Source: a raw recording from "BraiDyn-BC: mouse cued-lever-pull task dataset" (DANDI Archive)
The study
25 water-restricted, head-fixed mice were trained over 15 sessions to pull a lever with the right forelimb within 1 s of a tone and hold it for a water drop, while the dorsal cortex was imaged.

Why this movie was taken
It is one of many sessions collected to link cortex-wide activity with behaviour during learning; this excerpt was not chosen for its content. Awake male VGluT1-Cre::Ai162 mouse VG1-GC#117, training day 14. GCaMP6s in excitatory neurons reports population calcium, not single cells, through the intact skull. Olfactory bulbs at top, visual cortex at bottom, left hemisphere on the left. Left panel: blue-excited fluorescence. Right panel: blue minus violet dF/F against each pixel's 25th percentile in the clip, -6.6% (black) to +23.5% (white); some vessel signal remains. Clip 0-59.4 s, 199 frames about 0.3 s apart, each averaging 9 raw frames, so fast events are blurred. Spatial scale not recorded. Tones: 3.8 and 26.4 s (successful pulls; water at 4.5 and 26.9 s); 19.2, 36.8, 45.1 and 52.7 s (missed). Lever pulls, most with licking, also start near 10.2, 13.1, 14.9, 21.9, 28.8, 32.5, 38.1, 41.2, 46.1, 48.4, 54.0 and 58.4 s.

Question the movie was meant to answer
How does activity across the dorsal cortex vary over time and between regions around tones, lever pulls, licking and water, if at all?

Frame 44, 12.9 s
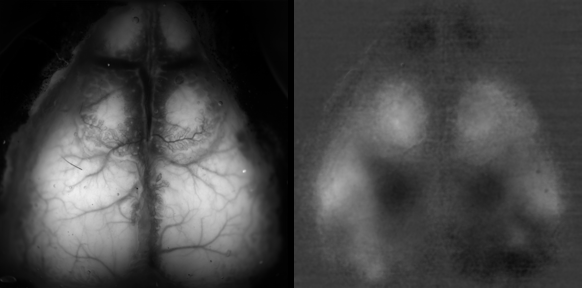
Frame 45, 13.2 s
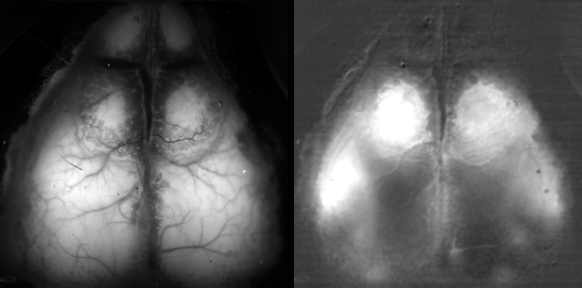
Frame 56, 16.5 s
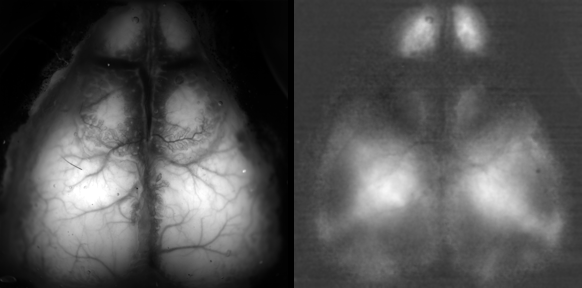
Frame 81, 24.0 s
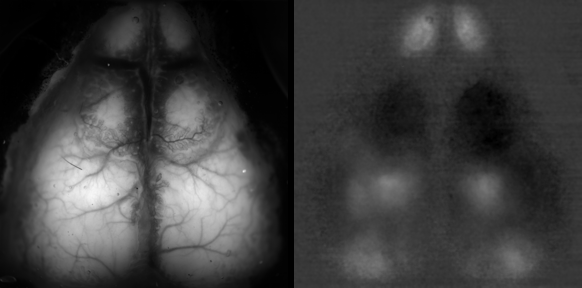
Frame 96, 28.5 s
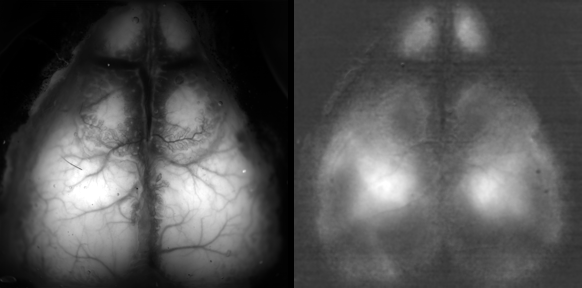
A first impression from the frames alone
The cortex repeatedly adopts two opposite maps: frontal and lateral on with foci silent, or foci on with frontal cortex silent. Frames: at 12.9, 37.2, 41.1, 45.6 and 52.5 s frontal and lateral fields are active around round, dim foci. At 24.0 and 35.4 s, and largely at 16.5-16.8 s, the foci are active while frontal cortex is at or below reference. The dim foci are as compact as the active ones, so the same domains seem to flip. The first map occurs with the load sensor near its floor and no licks (37.2, 52.5 s), and at 52.5 s it fades well before the next pull. Knowledge: limb and orofacial areas can be recruited separately. Inference: the maps may be an orofacial or ready state versus a limb or posture feedback state, with suppression of limb cortex in the first. Unrecorded facial movement could explain the first map.

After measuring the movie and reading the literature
Limb-like cortical spots follow movement; opposite maps unproven
Paired spots in probable limb-sensing cortex follow body movement in all six one-minute clips (more closely than the cortex as a whole in five), and frontal cortex is sometimes active without them, but the two "opposite maps" are no more opposite than those found by choosing other pairs of regions the same way.

The frames are as the first reader described. At the named times two frontal fields and the lateral cortex brighten around dim paired foci; at others the foci brighten while frontal cortex is near or below reference. The pattern survives in blue fluorescence alone and in the hemisphere not used to choose the frames.

The claim of two opposite maps does not hold up as something special. Average map 1 and map 2 are spatially opposite (r = -0.76), but choosing frames by the same rule from other region pairs gives the same value (median -0.77), so the selection itself makes the mirror image. Frontal and focus signals are positively correlated in 6 of 6 movies, and in this clip both being on is the commonest class (74 of 199 frames). No movie passes directly from map 1 to map 2, though nine direct returns occur.

The firmest result is about the foci. They follow the load sensor in 6 of 6 clips from four mice (r = 0.79-0.89), and do so beyond whole-cortex signal in 5 of 6; rec_16130790 fails (0.03). By position they are probably limb or trunk somatosensory cortex, but there is no atlas or scale. They are not the only place that follows load. Frontal activity has no consistent tie to load once the foci are removed, so it can be on in still moments. Its driver is untested: whisking, mouth movement, preparation and alertness all remain possible. In this clip 13 of 16 map-1 frames fall just before a pull, but four of the other five movies show no such enrichment and the fifth has three frames.

Suppression of limb cortex is not supported. The foci were lower in map 1 than in generally quiet frames in 1 of 6 movies, on three frames, and fell slightly more than matched controls during frontal surges in 1 of 6. Individual surges in 729 and 900 did fall more, and both tests are small. A negative residual remains in three of six movies after lag and shared signal are removed; it may be a product of that regression.

A similar map 1 is clear in two other movies, rare in two and midline-weighted in one. The source paper reports brief secondary-motor and longer limb-area signals around pulls. The nearest work opened already shows hindpaw cortex active in locomotion with little frontal activation, and frontal and lateral fluctuations at rest. What remains is a lever-task example of movement-specific cortical activity.

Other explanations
1. Selection of frames by opposite signals creates the opposite maps - about 0.7 for the mirror appearance, though not for the existence of the named frames. For: null pairs give the same mirror r in 4 of 5 testable movies and more strongly in 1.
2. Active limb-cortex suppression - about 0.08. Test: foci in map 1 vs both-low frames, -1.9 vs -3.1, -1.0 vs -1.9, -3.0 vs -2.3, -0.5 vs -1.4, -1.3 vs -3.8, -1.0 vs -1.0: lower in 1 of 6, with 3 frames; both classes require foci <1%, so this is a weak test. Matched surges without limb rise vs controls: 0.11 vs -1.47 (n=7), -1.73 vs -1.77 (4), 0.30 vs -0.80 (2), -0.24 vs -1.80 (5), -0.60 vs -0.90 (1), -1.21 vs -1.03 (10, overlapping): further fall in 1 of 6, small. For suppression: in 900 surges at 21.0-21.3 s fell -4.0/-3.6 vs -2.3/-1.5; in 729 at 5.4 s -3.7 vs -1.8 and 27.0 s -3.0 vs -0.4. Low-load foci, frontal high vs low: main -0.9 vs -0.5, but higher when frontal is high in the 4 others testable.
3. Ready state before pulls - about 0.15. For: main 13 of 16 frames within 1.2 s before a pull, no circular shift as high. Against: not enriched in 729, 929, 790, 900 (p 0.54, 0.36, 0.48, 0.14); 721 p 0.03 on 3 frames.
4. Tone response - 0.05. 9 of 19 after a tone in main; 9 of 30 vs base 0.22 in 729; 0 in 929 and 900; 52.2-52.5 s precedes its tone.
5. Discrete toggling - 0.05. Direct 1->2: 0 in six movies; direct 2->1: 9 (1, 2, 0, 3, 0, 3), after dropping intermediate frames, so direct returns do occur.
6. Haemodynamics, motion or projection - 0.03 for existence. Blue alone keeps the pattern, but implied violet reaches -4.9% at map-2 foci, and map-2 counts fall to 9 of 20 in 900 and 4 of 14 in 790 in blue.

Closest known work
NEAREST: PMC10592480 (Shahsavarani 2023; opened). Hindpaw sensory cortex is strongly active in locomotion with minimal net anterior-lateral frontal activation, while frontal, lateral somatosensory and visual areas fluctuate at rest. Same: limb cortex follows movement; frontal can be active without it. Left as new: only the lever-task example and its counts; their work concerns locomotion and 10-s correlation states.
PMC9671502 (Mitelut 2022; opened): motor/limb signals change seconds before self-initiated pulls, with a negative phase. Differs: no frontal+lateral map.
PMC8285666 (Esmaeili 2021; opened): frontal/whisker excitation with tongue/jaw suppression before delayed licking. Differs: region, cue, and it has electrophysiology and optogenetics.
PMC10120783 (opened): M2 at locomotion start/stop, S1 in walk; whisking around start. PMC5328594 (opened): cortical motifs; no matching two-map case in passages read.
PMC6608481, PMC6768091: not in collection; leads only.

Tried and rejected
Rejected or unsupported: special mirror-image maps; general pre-pull meaning; suppression (weak and small tests); discrete toggling (with 9 direct 2->1 returns against it); pure artefact. 
Could the processing have made it? Left-minus-violet subtraction: not the pattern itself, since blue alone keeps it, but it enlarges map-2 foci. The per-pixel 25th-percentile zero makes 'below reference' partly arbitrary. Nine-frame averaging limits lags to about 0.3 s and blurs order. Load is available only as 2-s means. One-minute excerpts leave few events. Wide-field scatter can make an inactive domain look like a sharp hole. ROIs were placed by eye from variance and component maps, after seeing the data. The 13 of 16 count uses the frontal+lateral mean; the 19-frame count uses frontal alone.
Not runnable: face/whisker/paw motion, atlas, full session, inhibition.

